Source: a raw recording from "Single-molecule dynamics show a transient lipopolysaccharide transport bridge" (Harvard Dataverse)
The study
The authors label one subunit of the machine (LptA, B, C, D or E), which carries LPS from the inner to the outer membrane, and record single molecules in bacteria (inferred to be live Escherichia coli) under different conditions.

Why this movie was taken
It is one of many recordings collected to track labelled LptC, the inner-membrane-anchored subunit, with and without arabinose induction of LptC(G153R), a mutant with disrupted LptA binding. This is an uninduced control, without arabinose. Yellow to white: labelled LptC (the file name suggests a JF dye; tag and exact dye unknown), by TIRF, which lights only the cell side next to the coverslip. Blue: cell bodies, from one inverted phase-contrast still taken about 20 s earlier and repeated in every frame; it cannot show change and may be offset. First 150 of 500 frames, 0.10 s apart, 0 to 15.2 s; no stimulus. Spot-rich 30.7 µm crop, 0.080 µm per pixel, smoothed, background-subtracted, fixed contrast; no bleach or drift correction. Spots may bleach, blink or leave the lit zone; some may be dye on the glass.

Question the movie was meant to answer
How do labelled LptC molecules behave over time in cells where the mutant is not induced?

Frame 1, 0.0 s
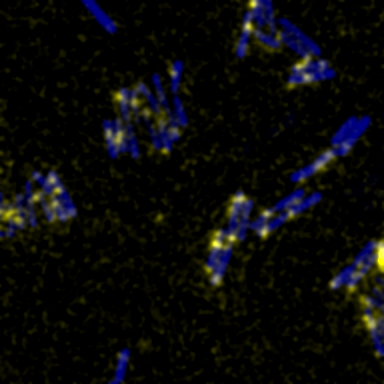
These rod-shaped bacteria, presumably E. coli, must keep moving lipopolysaccharide (LPS) from the inner membrane, where it is finished, to the cell surface. From other work, the ABC transporter LptB2FG uses ATP to pull LPS out of the inner membrane and pass it to LptC, which is anchored there by a single helix. LptC's periplasmic domain hands LPS to LptA, which bridges the periplasm to LptD/E in the outer membrane. Outer-membrane proteins barely diffuse, so an LptC tied into a complete bridge should be nearly still, whereas LptC outside a bridge should wander through the fluid inner membrane. Spot motion is therefore a readout of assembly, and this uninduced control gives the baseline without induced LptC(G153R), which binds LptA poorly.

At the start, labelled LptC lies mostly on the cells, as discrete spots and blurrier patches along the flanks and near some poles, with no single preferred site. Many cells carry several spots, while a few isolated rods show almost none, probably reflecting uneven labelling or contact with the lit zone. The brightest patches probably hold several overlapping molecules, and the faint spot away from any cell may be dye on the glass. One frame cannot separate bridged from free LptC; persistence in place will be the test.

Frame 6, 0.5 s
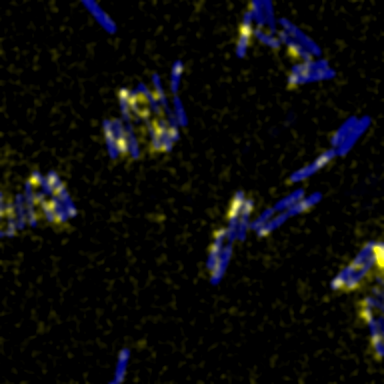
Within half a second LptC splits into two behaviours, as expected if some molecules are held in place while others roam the inner membrane. In the crowded cell groups, several spots stay put for a few tenths of a second, including those at neighbouring cell ends in the left-hand group, one of which brightens late. Elsewhere the pattern is redrawn from one tenth of a second to the next: the paired rods lose most of their flank spots, keeping mainly one near a pole.

A free inner-membrane protein at 0.1 to 0.4 µm²/s (0.4 was measured for a model protein with one membrane helix, PMC4276291) would wander about 0.4 to 0.9 µm in this time, enough to scramble the pattern. Held spots could be LptC in bridges, but half a second is too short to tell them from slow diffusers, and in crowded cells crossing molecules, blinking or bleaching can mimic movement. The off-cell spot flickers without moving, supporting dye stuck to the glass.

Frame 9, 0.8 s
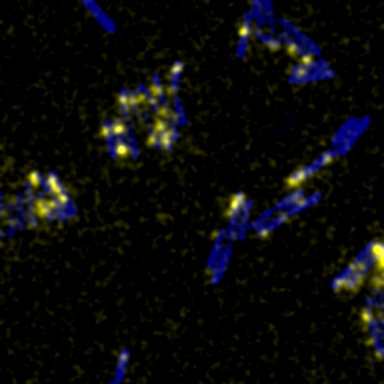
Some LptC is now holding position long enough to look tethered, while other LptC keeps turning over around it. Across these four frames, one spot on the slender rod in the upper group, one at a cell end in the left-hand group and one near a pole in the central group stay within about a spot width. That supports restraint, probably by LptA bridges, though slow diffusion or successive molecules at a crowded site could look similar.

In contrast, the long rod beside the sparsely labelled pair gains an LptC spot at 0.6 s, about 2.4 µm from its older one, and by 0.8 s signal reaches the free pole nearly 1 µm further on. The older spot keeps its brightness throughout, so it did not travel along the cell. LptC more likely entered the lit zone near the pole, or its dye recovered from a dark state, and then moved toward the tip.

The lower rods of the central chain lose most flank spots over the same interval, through wandering, blinking or bleaching.

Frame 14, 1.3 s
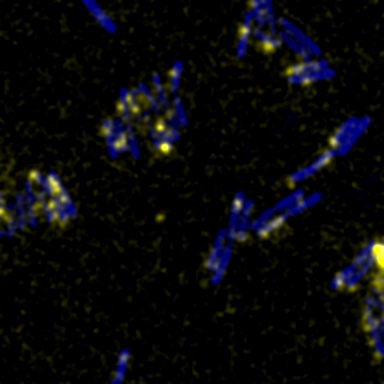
Within one short cell of the group beside the slender upright rod, LptC seems to show both behaviours side by side. One spot stays within about a spot width for all 0.5 s, as expected for LptC held in a bridge. Just below it, the brightest signal shifts roughly 0.6 µm toward the cell end from 1.0 to 1.3 s. That suits free diffusion in the inner membrane, although a weaker neighbouring spot brightening could mimic the shift. The neighbouring short cell loses its two bright spots one after the other.

Restrained LptC also persists on the slender rod in the upper group and at the cell end in the left-hand group, though dimmer. The signal gained at the long rod's free pole mostly fades by 1.3 s, so that LptC was visible there only briefly, through departure, blinking or bleaching. The off-cell spot returns and holds its place, arguing against stage drift as the cause of movement.

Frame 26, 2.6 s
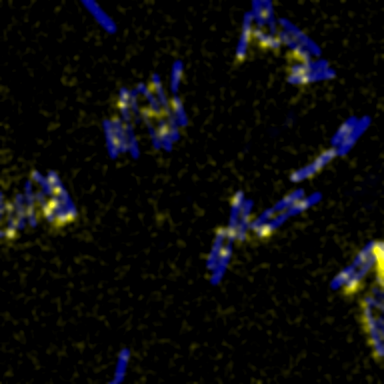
The restrained LptC molecules now sort by lifetime. The firmest candidates for LptC in a bridge lie near the lower pole of the paired rods in the central group and, in the left-hand group, at the outer rod's upper end and between the rods. Each has been visible almost continuously since 0.0 s and wanders by only about 0.1 µm, no more than the dye on the glass. The paired-rod signal rises above its steady level near 1.7 to 2.0 s and again by 2.6 s, as if a second molecule joins it. Free LptC would have wandered off, though dye stuck to the glass under a cell could look alike. On the same outer rod, a flank site also holds, apart from dimming near 2.1 s.

Other candidates end: the left-hand cell-end spot is lost by 1.5 s and the held spot in the short cell by 1.7 s. Release from a bridge, bleaching or blinking would all look this abrupt.

The lower rods of the central chain, nearly dark at 2.1 s, show several spots by 2.6 s, so permanent bleaching alone cannot explain the turnover; LptC is re-entering the lit zone or dyes are recovering. The long rod's free pole also brightens again at 1.5 s, so its earlier fading was not final.

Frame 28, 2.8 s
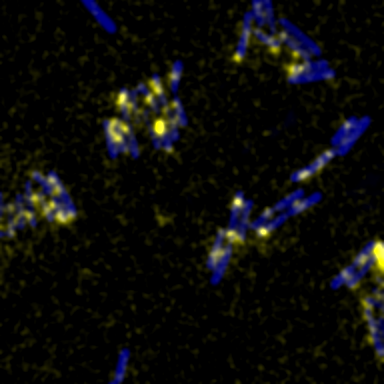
LptC mostly redistributes and turns over here, while the strongest candidates for bridged molecules hold. LptC near the lower pole of the paired rods stays within about 0.1 µm, unbroken since 0.0 s and still above its steady brightness, as expected if an LptA bridge anchors one molecule while another lingers beside it.

In a short cell of the upper group, LptC signal climbs stepwise over 0.2 s to the brightest in that group, shifting only about 0.5 µm. Probably another molecule joined a slow or held one, or LptC moved closer to the glass; brightness alone does not show bridge formation. In the neighbouring short pair, a compact LptC spot persists to 2.7 s, then signal spreads around it as an arc, suggesting newly visible molecules or motion blur.

Several of the left-hand group's LptC spots dim meanwhile, including its flank candidate, so illumination rising everywhere cannot explain the gains. In the central chain's lower rods, two LptC spots give way to one diffuse patch, consistent with mobile LptC.

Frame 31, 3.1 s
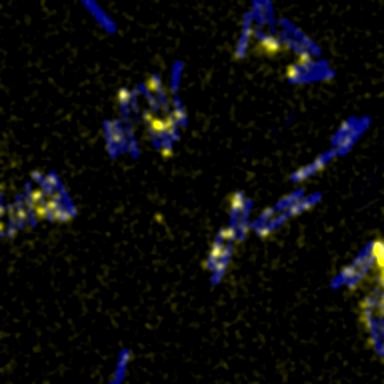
LptC in two neighbouring short-cell clusters of the upper group now behaves in opposite ways, as expected if some molecules are restrained while others roam the inner membrane. The bright LptC that built up by 2.8 s stays within about a spot width through 3.1 s, with weaker signal appearing around it at the end. That favours a held or slow molecule over a brief crossing, but does not prove an LptA bridge. A second compact focus, at the group's top end, also holds over these 0.3 s. In the adjacent pair, the LptC arc fades stepwise to a faint remnant; LptC probably dispersed or left the lit zone, though bleaching or blinking of a few dyes would look the same.

The slender upright rod brightens at 2.9 s, then loses its spot by 3.1 s, ending or interrupting that residence. LptC near the paired rods' lower pole falls back to its earlier level without moving, as if an extra molecule left and the held one stayed, now in place for 3.1 s. In the central chain's lower rods, the diffuse patch resolves into separate spots, so LptC there is still redistributing or changing visibility.

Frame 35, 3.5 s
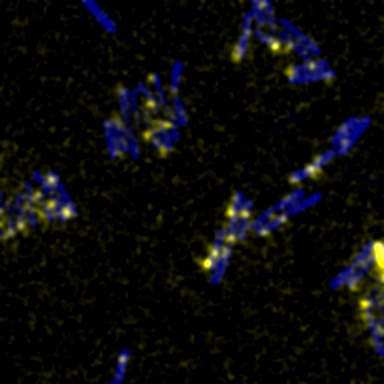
The apparently anchored LptC cluster now comes apart, while a new one builds elsewhere, so residence at these sites looks temporary. In the short-cell cluster below the slender upright rod, the bright LptC holds through 3.2 s, dims at 3.3 s, appears as two comparable spots at 3.4 s, and leaves only a weaker streak and a flank spot by 3.5 s. Several overlapping molecules losing dyes one by one or separating would give this graded decay; release from LptA bridges is possible but not shown.

In the central chain's lower rods, LptC appears at one outer edge by 3.2 s and brightens in place through 3.5 s as neighbouring spots fade. Mobile LptC was probably captured or slowed there, though a molecule settling deeper into the lit zone could look alike. At the chain's other end, the pole spot gives way to two flank spots, consistent with unrestrained LptC.

LptC at the paired rods' lower pole keeps its place and brightness, 3.5 s after it was first seen, and the left-hand group's two oldest sites hold with it.

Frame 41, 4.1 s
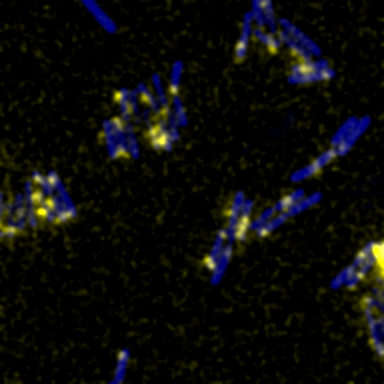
Some LptC stays anchored here while LptC nearby turns over. In the left-hand group, one molecule between the rods and another at the outer rod's upper end stay within about 0.2 µm for another 0.6 s, whereas free LptC would typically wander at least 0.5 µm. Both have held since 0.0 s, about 4 s in all. That suits bridge-bound LptC, though immobile LptC without LptA would look the same. New LptC signal brightens beside them at 4.0 to 4.1 s.

In the short-cell cluster of the upper group, LptC is compact and bright from 3.7 to 3.9 s, then smears, and signal peaks about 1.4 µm away by 4.1 s. One membrane protein is unlikely to cover that in 0.2 s, so different molecules probably became visible there.

LptC at the central chain's outer edge nearly vanishes at 3.6 to 3.7 s, then recovers within about 0.3 µm, consistent with a held molecule blinking or with site reuse. It did not simply brighten and stay, as a single lasting capture would. The paired rods' lower-pole signal fluctuates about a steady level and never disappears, reaching 4.1 s.

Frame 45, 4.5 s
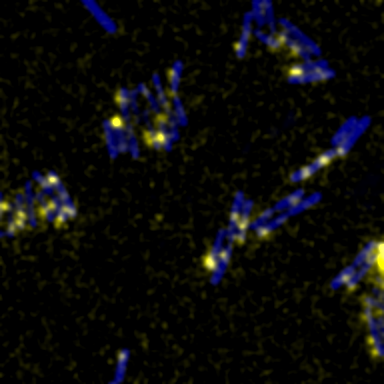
LptC keeps sorting into sites that hold and sites that turn over within tenths of a second. At the left-hand group's outer-rod upper end, LptC stays within about a spot width and is brightest at 4.5 s, a residence unbroken since 0.0 s, while the spot at the neighbouring cell end fades. The paired rods' lower-pole candidate also reaches 4.5 s, and LptC at the central chain's outer edge persists more loosely, brightening at the end. Such restraint fits LptA bridges, though it does not identify them.

In the upper group's short-cell cluster, the broad LptC patch resolves by 4.3 s into two foci about 1 µm apart. One dims by 4.5 s while the other holds, so that patch probably contained several molecules.

LptC at one end of the adjacent short pair vanishes by 4.3 s. A compact signal brightens abruptly at the opposite end at 4.5 s, probably through entry into the lit zone or dye recovery; its residence is untested.

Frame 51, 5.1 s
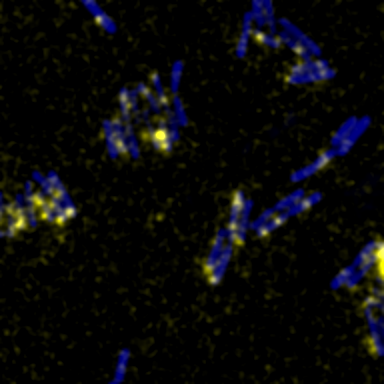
LptC residences end at several sites in this interval, while others outlast them, so restraint lasts very different times from site to site. In the upper group's adjacent short pair, the compact LptC that appeared at 4.5 s dims stepwise and is gone by 4.8 s, so its stay was brief. The left-hand group's outer-rod upper-end LptC holds to 4.9 s, then is nearly lost within about 0.2 s, ending a residence of about 5 s. Signal about 1 µm away along the flank is already visible beside it at 4.8 to 4.9 s, so that is a separate molecule, not the released one. A drop this sharp suits one dye bleaching or one molecule unbinding. LptC at that group's lower corner persists throughout.

The short-cell cluster keeps a bright LptC focus within about a spot width while its neighbour fluctuates and nearly fades by 5.1 s, consistent with held LptC beside more transient molecules. The paired rods' lower-pole candidate reaches 5.1 s without a break.

At the central chain's outer edge, signal weakens and by 5.1 s lies nearer the pole, weakening the case for a single anchor there. A nearly empty isolated rod, which showed only brief signal near 1.2 to 2.0 s, regains LptC at 5.0 to 5.1 s.

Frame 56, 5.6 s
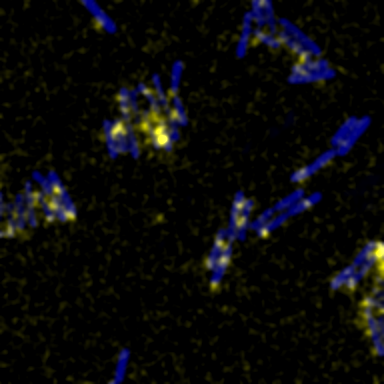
LptC keeps mixing brief and longer residences. In the upper group's adjacent short pair, the signal midway along the rods is replaced by signal about 1.6 µm nearer one end at 5.2 s, which brightens by 5.4 s and remains there, broadened, at 5.6 s. A single LptC would rarely diffuse that far in 0.1 s, so other molecules probably became visible. The short-cell cluster's focus also holds, extending its residence to about 1.3 s, while its elongation and neighbouring spots suggest several molecules.

In the central chain, LptC at the upper pole is compact and bright from 5.2 to 5.4 s, then gives way to two flank spots, consistent with brief slowing and release, or molecular turnover. The paired rods' lower-pole candidate reaches 5.6 s at steady brightness, still suggestive of an LptA bridge.

Along the long rod, LptC signal appears roughly 2 µm nearer the free pole while the older signal is still visible at 5.5 s, so these are different molecules. The isolated rod's LptC disappears at 5.4 s and is back within about 0.3 µm by 5.6 s, as a blinking dye or a brief exit from the lit zone would give.

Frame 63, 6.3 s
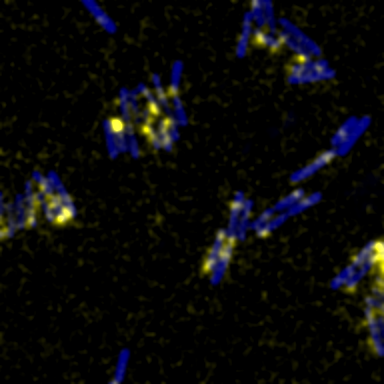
LptC is collecting into a durable focus in one pair of cells while a longer-held focus nearby comes apart. In the upper group's adjacent short pair, the broadened signal tightens by 5.7 s and stays within about a spot width through 6.3 s, so residence near this end reaches about 1.1 s. Its high brightness suggests several restrained or slow molecules, not one bridge. The neighbouring cluster's focus holds until 5.8 s, about 1.5 s in all, then breaks into weaker spots, as expected if molecules separate or their dyes bleach one by one.

At the left-hand group's lower corner, diffuse LptC becomes compact by 5.9 s, then appears as two close spots at 6.3 s, so this long-lived site also probably holds more than one molecule.

In the central chain, the upper-pole LptC fades after 6.1 s, while signal returns at the lower rods' outer edge, favouring site reuse or blinking. The paired rods' lower-pole candidate reaches 6.3 s at steady brightness. With no gap in the signal, one held molecule fits better than a series of replacements, though dye fixed to the glass would also last this long.

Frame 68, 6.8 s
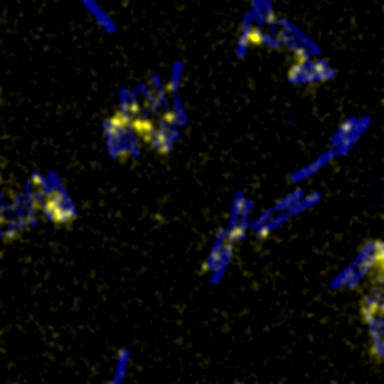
The concentrated LptC in the upper group's adjacent short pair now disperses, ending a residence of about 1.3 s. It stays compact through 6.5 s, stretches into two joined foci at 6.6 s, and becomes several weaker spots by 6.8 s. That break-up supports the earlier reading that it held several molecules, which now separate or lose dye signal at different times. Synchronous release from LptA bridges is not needed to explain it.

In the neighbouring cluster, separate LptC foci give way to a broad patch, then a close doublet, so molecules there are still rearranging. Near the left-hand group's upper end, an LptC spot shifts roughly 0.8 µm toward the cell tip between 6.5 and 6.8 s. Its intermediate positions suit one mobile membrane molecule, though spot exchange remains possible.

LptC at that group's lower corner persists but spreads along the flank. The paired rods' lower-pole candidate reaches 6.8 s unbroken, still compatible with a bridge, while the central chain's outer-edge signal weakens again.

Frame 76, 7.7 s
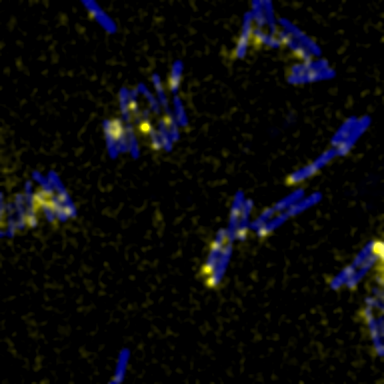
LptC narrows to one compact focus in the upper group's short-cell cluster, while in the adjacent short pair it gathers and spreads again. The cluster's doublet becomes an elongated patch by 7.1 s and a single sharp spot at 7.5 to 7.7 s, consistent with one restrained LptC, or a few close together, remaining after neighbours move off or bleach. In the pair, LptC flares within about 0.2 s into a focus too large and bright for one molecule, holds through 7.3 s, then dims into a broad patch. Mobile LptC blurring during exposure would look like this; the sharp neighbour argues against general defocus.

In the central chain, LptC brightens at the outer edge from 7.3 s, joined by a pole focus at 7.7 s, again favouring site reuse. LptC also builds up at the long rod's free pole. The left-hand group's lower-corner signal disperses, so that residence ends or weakens. The paired rods' lower-pole candidate persists to 7.7 s at steady brightness, as a long-lived bridge would.

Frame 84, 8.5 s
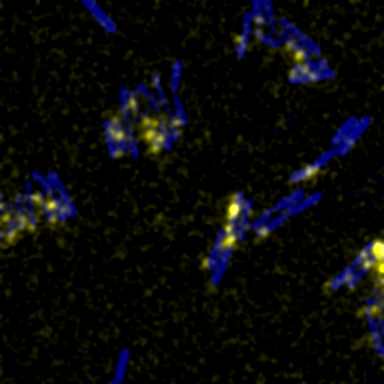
LptC in the central chain switches sites, with old foci fading as new ones form along the same row of cells. The outer-edge and pole foci hold through 7.9 s, then fade almost completely by 8.2 s, although the outer edge faintly returns. At the lower rods' opposite end, LptC appears at 8.0 s and recurs to 8.5 s. It lies about 2.6 µm away, and the older foci are still visible when it appears, so these are different molecules. In the upper rods, nearly dark at 8.0 s, LptC builds near the pole and becomes compact by 8.4 s, suggesting slowed or clustered molecules, though their residence is still short.

The short-cell cluster's sharp focus broadens at 7.8 s and becomes several spots, so its restraint was brief or neighbours joined it. The adjacent pair's broad LptC patch disperses. An off-cell spot, probably dye on the glass, flickers in place, so drift does not explain these shifts. The paired rods' lower-pole candidate reaches 8.5 s without a gap, consistent with anchoring.

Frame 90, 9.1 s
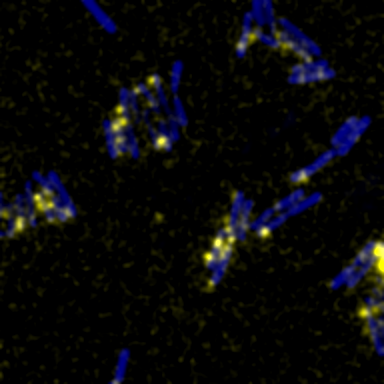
LptC leaves the central chain's upper rods and becomes prominent along the lower rods. The compact focus near the upper pole holds only to 8.6 s, then fades over 0.2 to 0.3 s, so its stay was brief. Where the two sets of rods meet, LptC stays within about a spot width to 8.9 s, about 0.9 s since it appeared, then dims as several spots gain signal along the lower rods. Some may be released molecules, but newly visible ones are equally possible. LptC also appears at the lower rods' far pole at 8.8 s and remains.

The short-cell cluster's scattered LptC narrows to one compact focus by 9.1 s, while the adjacent pair's LptC gathers at one end, peaks near 9.0 s, then separates into spots. These opposite changes favour local redistribution or dye turnover over a field-wide focus change.

The paired rods' lower-pole candidate brightens from 8.7 s, the third such rise above a baseline that has not been interrupted in 9.1 s. An LptC that stays put, joined now and then by a second molecule, fits this better than blinking or site reuse.

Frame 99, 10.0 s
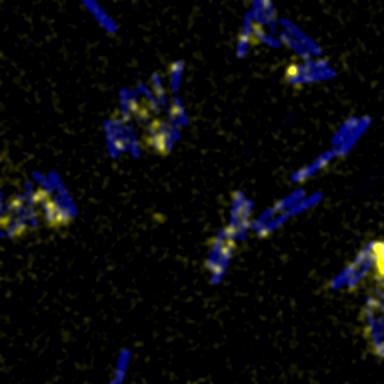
LptC gains a new, compact residence in the short rods at the end of the upper right-hand group, while most other sites keep turning over. Signal first gathers near one cell end at 9.4 s, is found about 1 µm away by 9.5 s, then brightens and stays within a spot width to 10.0 s. Mobile LptC may have been captured there, perhaps into an LptA bridge, but entry into the lit zone or arrival of a second molecule could also brighten it. Only 0.5 s of stillness is seen so far.

In the short-cell cluster, the focus enlarges and peaks at 9.6 to 9.7 s, then splits, so it probably holds several slow molecules. The adjacent pair's LptC nearly disappears by 9.4 s, returns at one end at 9.6 s, and fades again by 9.8 s, which suits mobile or blinking molecules.

The paired rods' lower-pole LptC loses its extra brightness by 9.3 s and returns to its usual level. Even at its dimmest, near 9.6 to 9.7 s, it keeps about two-thirds of that level, so the held molecule has not left in 10.0 s.

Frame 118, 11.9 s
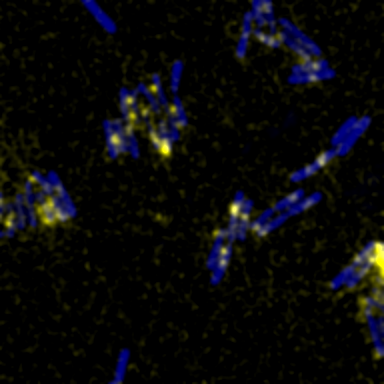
The compact LptC in the short rods at the end of the upper right-hand group proves a real but temporary residence. It stays within about a spot width through 11.2 s, dimming, and is gone by 11.4 s, about 1.8 s in all. LptC was probably restrained there, though its loss could mean release or bleaching.

In the short-cell cluster, LptC narrows from a broad patch near 11.0 s to a sharp spot by 11.6 s that remains, weaker, at 11.9 s, as if one restrained molecule outlasted its neighbours. Another compact LptC appears at 11.4 to 11.6 s on the rod just below the slender upright rod and holds its place. LptC signal at the cluster's lower end recurs throughout and brightens late. The long rod's free pole brightens at 10.3 s and fades by 11.0 s. The central chain's lower rods, nearly empty at 10.6 s, show several spots by 11.0 s.

Beside the paired rods' lower-pole LptC, a second compact LptC sits about 1 µm away from 10.6 to 11.8 s, then leaves. Two restrained molecules can thus share one cell end, and the older one, still unmoved, is a separate molecule.

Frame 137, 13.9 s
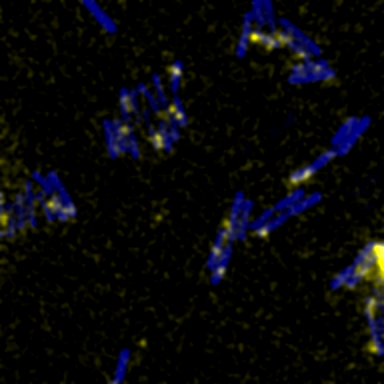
LptC shows its clearest side-by-side residences of the record in the upper group. On the rod just below the slender upright rod, one LptC has held since 11.4 s, and a second switches on about 0.8 µm away at 12.5 s; both stay within about 0.1 µm to 13.9 s, as bridge-bound LptC should. In the adjacent short pair, one spot stays within about 0.1 µm from 11.9 to 12.6 s, then fades as signal strengthens about 1.2 µm away, probably another molecule. The neighbouring cluster's bright lower-end signal also fades by 12.5 s, then recurs at 13.6 s.

At the end of the upper right-hand group, compact LptC returns at 12.6 s within about 0.2 µm of the site lost near 11.3 s and stays until 13.3 s, which suggests site reuse or a dye recovering in place. The left-hand group's lower corner regains LptC, which stays within about a spot width from about 11.9 to 13.4 s before shifting. Along the long rod, signal shifts from mid-cell to a compact free-pole focus by 13.6 s, about 3 µm away, probably through successive molecules.

The paired rods' lower-pole LptC is unmoved at 13.9 s. A new off-cell spot, settled by about 13.2 s, is probably dye on the glass.

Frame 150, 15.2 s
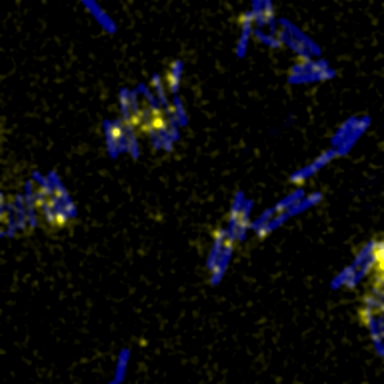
LptC ends the movie still switching between scattered and compact states. In the upper group, the adjacent short pair's LptC shifts among several sites, then becomes a sharp spot between 15.0 and 15.2 s. In the neighbouring cluster, a faint site at 14.8 s strengthens within about 0.3 µm as the lower-end signal, nearly 2 µm away, fades. Neither stay is long enough to show a bridge. Of the two neighbouring residences below the slender upright rod, one ends abruptly at 14.8 to 14.9 s after about 2.3 s, as one molecule bleaching or unbinding would, while the other holds to the end.

In the central chain, two adjacent foci build from 14.3 s, peak near 14.8 s and weaken by 15.2 s. They lie near where the two sets of rods meet; the outer edge used earlier, over 2 µm away, stays dark. Off-cell spots flicker in place, arguing against drift.

The paired rods' lower-pole LptC and the one between the left-hand group's rods are still in place after 15.2 s. Over the whole record, uninduced LptC mixes rapid turnover with restrained stays from tenths of a second to about 5 s, and a few longer still; bridges remain the likely restraint, but bleaching, blinking and glass-bound dye prevent reading binding lifetimes directly.

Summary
LPS leaves the inner membrane through LptB2FG, passes to LptC, and crosses the periplasm on LptA to LptD/E in the outer membrane. LptC tied into that bridge should barely move, whereas unbridged LptC should roam the inner membrane. From 0 to 15.2 s, LptC showed both kinds of behaviour. Many flank spots were redrawn within tenths of a second. Others held for seconds: the outer-rod upper end in the left-hand group (0.0 to 4.9 s), the end of the upper right-hand group (9.5 to 11.2 s, returning at 12.6 to 13.3 s) and two neighbouring spots below the slender upright rod (from 11.4 s, and 12.5 to 14.8 s). Two sites, near the paired rods' lower pole and between the left-hand group's rods, never moved or went dark. Bright foci formed and broke up, for example at 2.8 to 3.5 s and 5.7 to 6.8 s, probably because several molecules overlapped. The central chain switched sites repeatedly. Signal over the cells fell by only about a quarter, so permanent bleaching cannot explain most of the fast turnover. LptC kept appearing and fading throughout, as expected with no stimulus, so the mixture appears to be the baseline state.

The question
Without mutant induction, LptC is a mixed population: some is restrained at fixed sites, from tenths of a second to about 5 s and at a few sites longer, and some moves or turns over quickly. About a fifth of the spots seen on cells at any time belonged to sites held within about 0.2 µm for at least 1 s, roughly three times what chance overlap gives. The movie answers partly. Restraint shows best at 0.0 to 4.9 s in the left-hand group and after 11.4 s below the slender upright rod, where LptC wandered no more than dye on the glass; turnover shows at 0.0 to 0.5 s and 7.9 to 8.2 s in the central chain. Bridges probably cause some restraint, but LptA is not visible, and in other work an inner-membrane protein, TonB, was confined to about 0.27 µm by other means (PMC5147803). Crowding, blinking, bleaching and exit from the lit zone prevent reading bound fractions or lifetimes, and this control alone says nothing about the mutant's effect.

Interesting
1. LptC near the paired rods' lower pole stays within about 0.1 µm from 0.0 to 15.2 s without a gap, brightening three times and briefly joined by a neighbour 1 µm away; a site between the left-hand group's rods is as steady. These could be very long-lived bridges, or dye stuck to the glass under a cell, since an off-cell spot lasts just as long. Their persistence is clear; the cause is uncertain. Imaging LptD with sparsely labelled LptC, and an untagged, dye-treated strain, would separate these.

2. An exceptionally bright LptC signal sits at a cell end in the right-hand group, at the edge of the field, throughout the movie, while its shape changes. It could be clustered LptC, overlapping cells, or aggregated protein or dye in a damaged cell. Its persistence is fairly certain, but its identity is not. A viability stain and a membrane marker would help.

3. Labelled LptC differs between cells. The isolated rod at the upper edge shows little but a single spot at a time, mainly 5.0 to 7.8 s, which wanders; the one at the lower edge keeps a spot within about 0.3 µm for most of the first 5 s, then mostly empties. Such cells read single molecules most cleanly. The difference could reflect expression, labelling or contact with the glass; a biological cause is only a guess. Whole-cell imaging after saturating labelling, with a constitutive reference protein, would test it.

